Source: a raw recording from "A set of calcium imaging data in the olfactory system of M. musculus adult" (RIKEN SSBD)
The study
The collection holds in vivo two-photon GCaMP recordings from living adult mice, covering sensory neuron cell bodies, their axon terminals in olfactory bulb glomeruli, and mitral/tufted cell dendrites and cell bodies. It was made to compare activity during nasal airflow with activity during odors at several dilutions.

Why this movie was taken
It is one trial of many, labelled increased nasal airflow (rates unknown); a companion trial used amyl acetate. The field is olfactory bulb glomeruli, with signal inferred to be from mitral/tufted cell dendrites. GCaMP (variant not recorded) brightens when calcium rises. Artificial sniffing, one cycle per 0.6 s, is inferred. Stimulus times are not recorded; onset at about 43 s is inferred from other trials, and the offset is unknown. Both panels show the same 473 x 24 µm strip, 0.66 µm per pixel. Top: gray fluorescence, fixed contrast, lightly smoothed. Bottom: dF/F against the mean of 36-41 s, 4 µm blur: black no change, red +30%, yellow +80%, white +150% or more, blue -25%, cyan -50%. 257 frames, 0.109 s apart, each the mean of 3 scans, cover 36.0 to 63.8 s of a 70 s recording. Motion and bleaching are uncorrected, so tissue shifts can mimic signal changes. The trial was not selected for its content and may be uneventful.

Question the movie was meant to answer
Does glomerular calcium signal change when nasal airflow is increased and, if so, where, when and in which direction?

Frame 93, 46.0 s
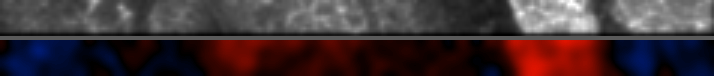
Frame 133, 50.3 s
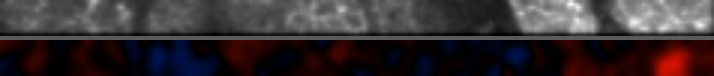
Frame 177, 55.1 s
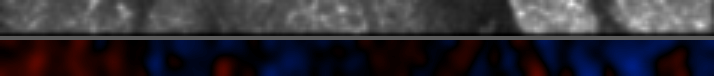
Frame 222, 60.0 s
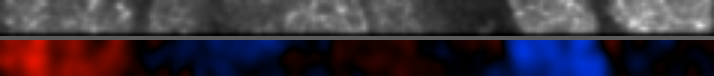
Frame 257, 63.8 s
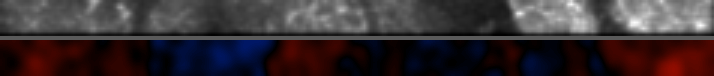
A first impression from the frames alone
Near 55.4 s the responding glomeruli fall below baseline while both end glomeruli brighten. Seen: from 55.8 s the complete bright glomerulus and the mid-strip glomeruli are below baseline in most sampled frames. The far-end and outermost glomeruli are mostly above baseline, and the sign flips at anatomical borders. The far-end rise and the outermost bouts last to the end, over 8 s. Inference: if airflow stops here, the bulb settles into a roughly inverted map, through release from lateral inhibition or through adapted sensory input in the responders. Established (cited in the notes): suppression usually matches reduced glutamate input and strong lateral inhibition is scarce, so an inhibitory link would be notable. A tilt of the focal plane could also give opposite signs in different places.

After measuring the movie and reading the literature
One edge glomerulus brightens as airflow response ends
In one mouse olfactory bulb recording, at about the time the response to stronger nasal airflow appears to end, one signal-processing unit at the edge of view that had been slightly dimmed became about 20% brighter, while some of the units that had responded dipped a little below their resting level.

What cannot be shown comes first. There is one airflow trial, no valve log, no reference channel, and the source paper could not be opened. That 55.4 s is the end of stronger airflow is inferred.

In this trial several olfactory bulb glomeruli brighten at about 43 s and adapt. The first reader saw the map turn over near 55.4 s, with responders sinking and both ends brightening. Tested against sham times in the same traces, 5 of 9 regions change more than chance drift would give. The clearest is the outermost left glomerulus. It dipped about 5% at onset, drifted up from about 47 s, then stepped at about 56.3 s to +22%, and was still +15% at the end of the excerpt. No sham step exceeded 7%. Its neighbor follows and may not be independent. Its sniff-locked pulsing rose from about 4% before the stimulus to 7% just before the step and 9.4% across it, so part of the change began during airflow.

Among responders, 6 of 6 regions are below baseline just afterwards, but 4 of 6 by over two prestimulus SD, one of those probably haze. One recovers before the end, and a later baseline window (41-43 s) removes the mean undershoot in two regions. The bright glomerulus and the far right glomerulus, on which the original picture leans most, move within the range of their own slow bouts.

The companion amyl acetate trial ends its response at a similar time, with 3 of 4 brightened regions clearly below baseline. The far right rise is absent, and the outermost left glomerulus behaves oppositely: bright during odor, fading after. Its sign thus depends on the stimulus. Rebound from suppression is not a rule: 2 of 5 suppressed regions across both trials rebound beyond sham, 3 do not. The inverted map, r = -0.86 here, is -0.55 with odor and -0.02 against the sustained odor map.

Could processing have made this? Averaging three scans and smoothing cannot create an 8 s rise of one sign in one glomerulus. Baseline choice alters the small undershoots but not the left rise (+20.1 with 41-43 s). The single plane cannot exclude depth change; in-plane shifts and blurs are too small. The excerpt hides the last 6 s.

I conclude that one glomerulus brightened around the inferred airflow offset, probably neurally, with mechanism open between sensory drive and release from inhibition. Offset excitation and rebound are known in juxtaglomerular neurons for odor. What would be new is an airflow-OFF glomerulus, resting on one glomerulus in one trial. Repeated airflow steps of varied length, with glutamate imaging and a reference channel, would decide.

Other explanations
1. Coincidence with slow spontaneous activity. About 12% for the left glomerulus, about 50% for the far right and bright glomeruli, which have bouts of the same size before stimulation. 
2. Focal-plane tilt, gain or bleaching. About 8% as main cause for the left glomerulus. Against: in-plane shift tiny, opposite signs at close timing, falls near the same time in a separate trial, and pulse amplitude rose to 7.0 while mean was near +5. For, and a correction of my first draft: across the step itself pulses grow 1.3-fold and fluorescence about 1.2-fold, so pulse size does not by itself exclude a gain or depth change there; constant background would weaken it further. Texture contrast in this glomerulus rose (slope 1.35), which rules out blur but could fit local activation or a depth change. 
3. Odor carry-over. Amyl acetate residue is unlikely: the strongest amyl acetate responder, 375-420 (+107), is at -3.5 after airflow offset. Other vapors cannot be tested. 
4. A global inverted map from lateral inhibition. About 4%. The map correlation is -0.86 in this trial but -0.55 (onset) and -0.02 (sustained) in the odor trial, and only 2 of 5 suppressed regions rebound.

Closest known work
Nearest: PMC3578271 (opened). Same: excitation at odor offset, and rebound above prestimulus firing in 4 of 7 odor-inhibited juxtaglomerular neurons. Differs: odor, single juxtaglomerular cells. What is left as new: one mitral/tufted-type glomerulus (cell type inferred), with airflow rather than odor, brightening for 8 s. 
PMC8059884 (opened): mitral/tufted suppression nearly always accompanies reduced glutamate; prolonged responses after odor. Differs: odor, no opposite-sign offset in matched passages. 
PMC8127944 (opened): cites excitatory rebound of tufted cells after inhibition (Cavarretta 2018, not opened) and includes 1 s after the plume for it. 
PMC3027679 (opened): airflow alone patterns mitral/tufted activity in rat; no offset passage matched. 
PMC3610170 (opened): apparent offset responses from sniff bursts in awake mice; here the rhythm stays near 1.67 Hz. 
PMC13116878 (opened): glomerulus-specific basal activity partly driven by airflow; no airflow-step passage matched. 
PMC11908152, PMC8474650, PMC4219419: searched for offset or rebound words, no match.

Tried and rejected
Dropped from my first draft after counting: that rebound follows suppression as a rule (2 of 5); that pulse doubling at the step excludes a focus change (1.3-fold across the step); that the bright glomerulus undershoots beyond its own variability in this trial. Inverted map as a general rule: -0.86 in this trial, weak in the odor trial. In-plane motion, blur, duplicates, saturation: not the cause. Amyl acetate residue: unlikely. Changed sniff rhythm: fitted 1.67 Hz throughout, and pulses in 285-360 return to 9-11 against 11 before. Registration failed for mid-strip in the odor trial at 50-55 s (9 pixel jump) and was not used. Two literature searches were refused by quota, so absence from print is not established.

